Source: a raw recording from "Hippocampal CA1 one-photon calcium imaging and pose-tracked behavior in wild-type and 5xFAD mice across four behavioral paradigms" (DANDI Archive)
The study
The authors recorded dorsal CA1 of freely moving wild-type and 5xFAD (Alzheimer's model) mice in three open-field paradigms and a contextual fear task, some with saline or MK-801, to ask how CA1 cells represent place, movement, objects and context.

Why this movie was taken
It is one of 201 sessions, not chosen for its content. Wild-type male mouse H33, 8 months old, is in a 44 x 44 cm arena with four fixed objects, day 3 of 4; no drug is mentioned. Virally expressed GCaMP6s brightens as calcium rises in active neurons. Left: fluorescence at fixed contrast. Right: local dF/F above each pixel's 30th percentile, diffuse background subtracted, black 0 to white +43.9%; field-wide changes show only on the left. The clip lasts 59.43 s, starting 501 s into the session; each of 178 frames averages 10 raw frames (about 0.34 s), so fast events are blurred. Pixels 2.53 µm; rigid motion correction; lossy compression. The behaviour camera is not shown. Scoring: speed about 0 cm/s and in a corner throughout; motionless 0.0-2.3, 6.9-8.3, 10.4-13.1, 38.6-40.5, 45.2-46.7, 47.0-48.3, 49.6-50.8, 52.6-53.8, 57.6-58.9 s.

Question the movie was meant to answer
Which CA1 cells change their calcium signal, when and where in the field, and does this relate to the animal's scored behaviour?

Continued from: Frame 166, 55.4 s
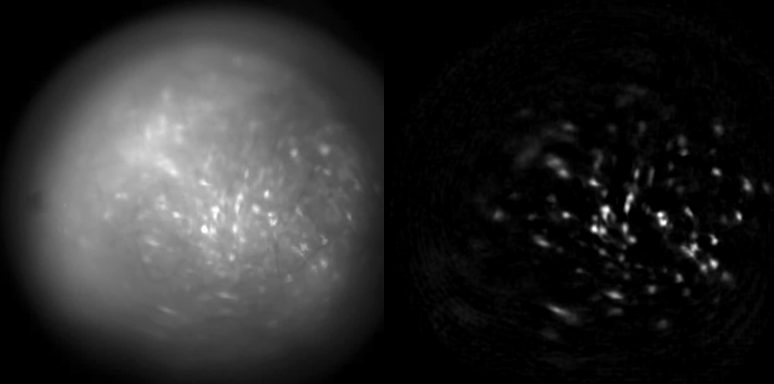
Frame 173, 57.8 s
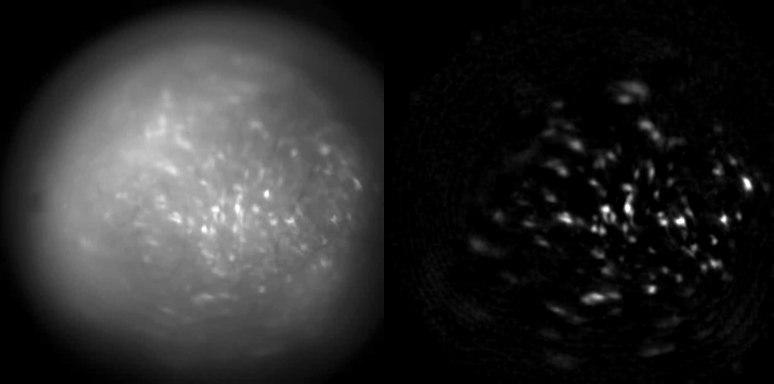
CA1 follows the broad recruitment with one small local rise, then brings in another scattered set just before immobility is scored at 57.6 s. Above the centre, two adjoining, blurred sources climb from 55.7 to 56.1 s and then fade, probably neighbouring cells slightly out of focus. Between 56.4 and 57.1 s, a soma just right of the fading two-cell burst brightens abruptly, together with a soma at the right margin, another between them and one toward the lower margin.

A left-of-centre source strengthens by 57.4 s, and an elongated lower source by 57.8 s. The lower-right branched cluster dims meanwhile, consistent with calcium clearance, while the elongated central soma stays bright, probably through repeated firing.

Shared excitation, possibly ripple-related, fits such widely spaced somata, and stopping cannot have triggered rises that precede stillness. Blurred patches at the top, far left and lower margin brighten too, so preparatory movement or a focus shift may contribute, although the sharp persisting neighbours argue against focus alone.

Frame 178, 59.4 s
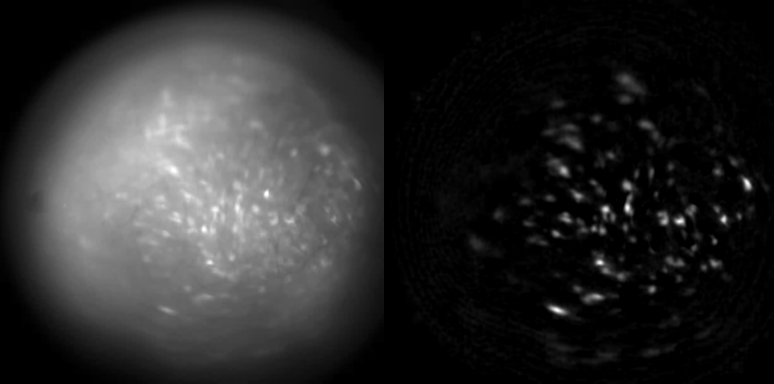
CA1 ends the clip by recruiting its lower and left side, this time within scored immobility. The elongated source near the lower left margin starts to rise by 58.4 s and is among the brightest by 58.8-59.1 s. Between 58.4 and 58.8 s a soma below the centre jumps from a faint signal, as a left-side soma, its blurred upper neighbour and several smaller left-hand cells brighten. The source capping the elongated central soma also strengthens, probably an adjoining cell. Shared excitation, possibly ripple-related, fits this spread, though the blurred left-side signals leave room for a slight focus shift.

After stillness ends at 58.9 s, a small pair toward the lower right and a source trailing from the soma below the centre appear by 59.4 s. The right-margin soma and the earlier lower source dim slowly as calcium clears.

Across the minute, recruitment occurred before, during and after stillness, so scored immobility alone does not set which cells fire. It did go with less overall activity: allowing 0.7 s for calcium to follow firing, about a quarter fewer sources rose per frame, and the diffuse glow sank in seven of nine still bouts, though not in this last one. This movie cannot identify the inputs responsible.

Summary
In dorsal CA1, excitatory input and local inhibition select which pyramidal cells fire. Spikes admit calcium, so GCaMP6s brightens quickly and fades over seconds; here isolated rises halved in about 2.4 s. A nearly stationary mouse's CA1 kept replacing its active set. Cells bright at 0 s faded while others joined one by one, and a local burst rose at the lower right at 13.4-14.1 s. Scattered cells rose together at 20.5-21.2 s, a broader set at 24.8-26.2 s, and further groups at 34.9-35.6, 36.3-36.9, 41.0-41.6 and 43.3-44.0 s. Most cells dimmed at 45.7-47.0 s, before a strong burst below the centre at 49.0-49.7 s. The broadest recruitment, at 51.4-52.0 s, gave way to touching cells firing right of centre by 53.7 s. Further sets joined at 54.7-55.1, 56.4-57.1 and 58.4-58.8 s. Shared excitation, perhaps from ripples or from arousal with small movements, could produce the larger steps, but neither was recorded.

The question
The movie answers this partly. It shows clearly that hundreds of sources, mostly from the centre to the right and lower parts of the field, changed calcium at different times; the active sets at 0, 17.8, 35.6, 49.7 and 59.4 s differ. Blur and overlapping neighbours leave some cell identities uncertain.

Scored immobility did not decide which cells fired: cells rose before it (36.3-36.9, 56.4-57.1 s), within it (58.4-58.8 s), after it (13.4-14.1, 41.0-41.6 s) and without it (20.5-21.2 s). It did go with lower overall activity. The diffuse glow fell in seven of nine still bouts, by 0.7-3.0%, and sloped downward more than at any other alignment of the bouts with the clip. With a 0.7 s lag, about a quarter fewer sources rose per frame; without a lag this was not clear. The glow need not be neuronal: neuropil, out-of-focus cells, blood flow and focus all feed the background in such recordings (PMC5871355). The lag was chosen afterwards, and this is one minute from one mouse. Because it stayed in a corner at about zero speed, locomotion, place and object coding cannot be judged.

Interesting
First, recruitment waxed and waned more than independently timed cells would. The clearest departures are near-silent spells (about 12.8-13.1, 40.0-40.3, 45.7-46.3 and 53.7-54.1 s) and the surge at 51.4-52.0 s; the other steps, taken singly, are within chance. The silent spells fall late in stillness or at its end. In head-fixed mice, small facial movements during immobility strengthened theta and raised firing about 1.7-fold in place cells whose field held the mouse (PMC13400744), so arousal is a candidate beside ripples. I am fairly sure of the pauses, unsure of the cause. Head acceleration, whisker video and field potentials would test it.

Second, touching cells right of centre brightened in steps at 52.4-53.7 s. They may share input, or one cell's light may contaminate the other's signal. The order looks real; local coupling is a guess. Demixing, two-photon imaging and repeats of the sequence across the session would test it.

Third, a soma right of centre was dim until 5.7 s, then rose again in about ten episodes, the last at 57.1 s, usually before its earlier calcium had cleared. Its dF/F is weak because this repeated firing raised its own baseline. Separate rises and slow falls suit a bursting pyramidal cell, but an interneuron is not excluded. A cell preferring this corner would behave this way, though the mouse never left to test that. Whole-session traces and cell-type labelling would help.

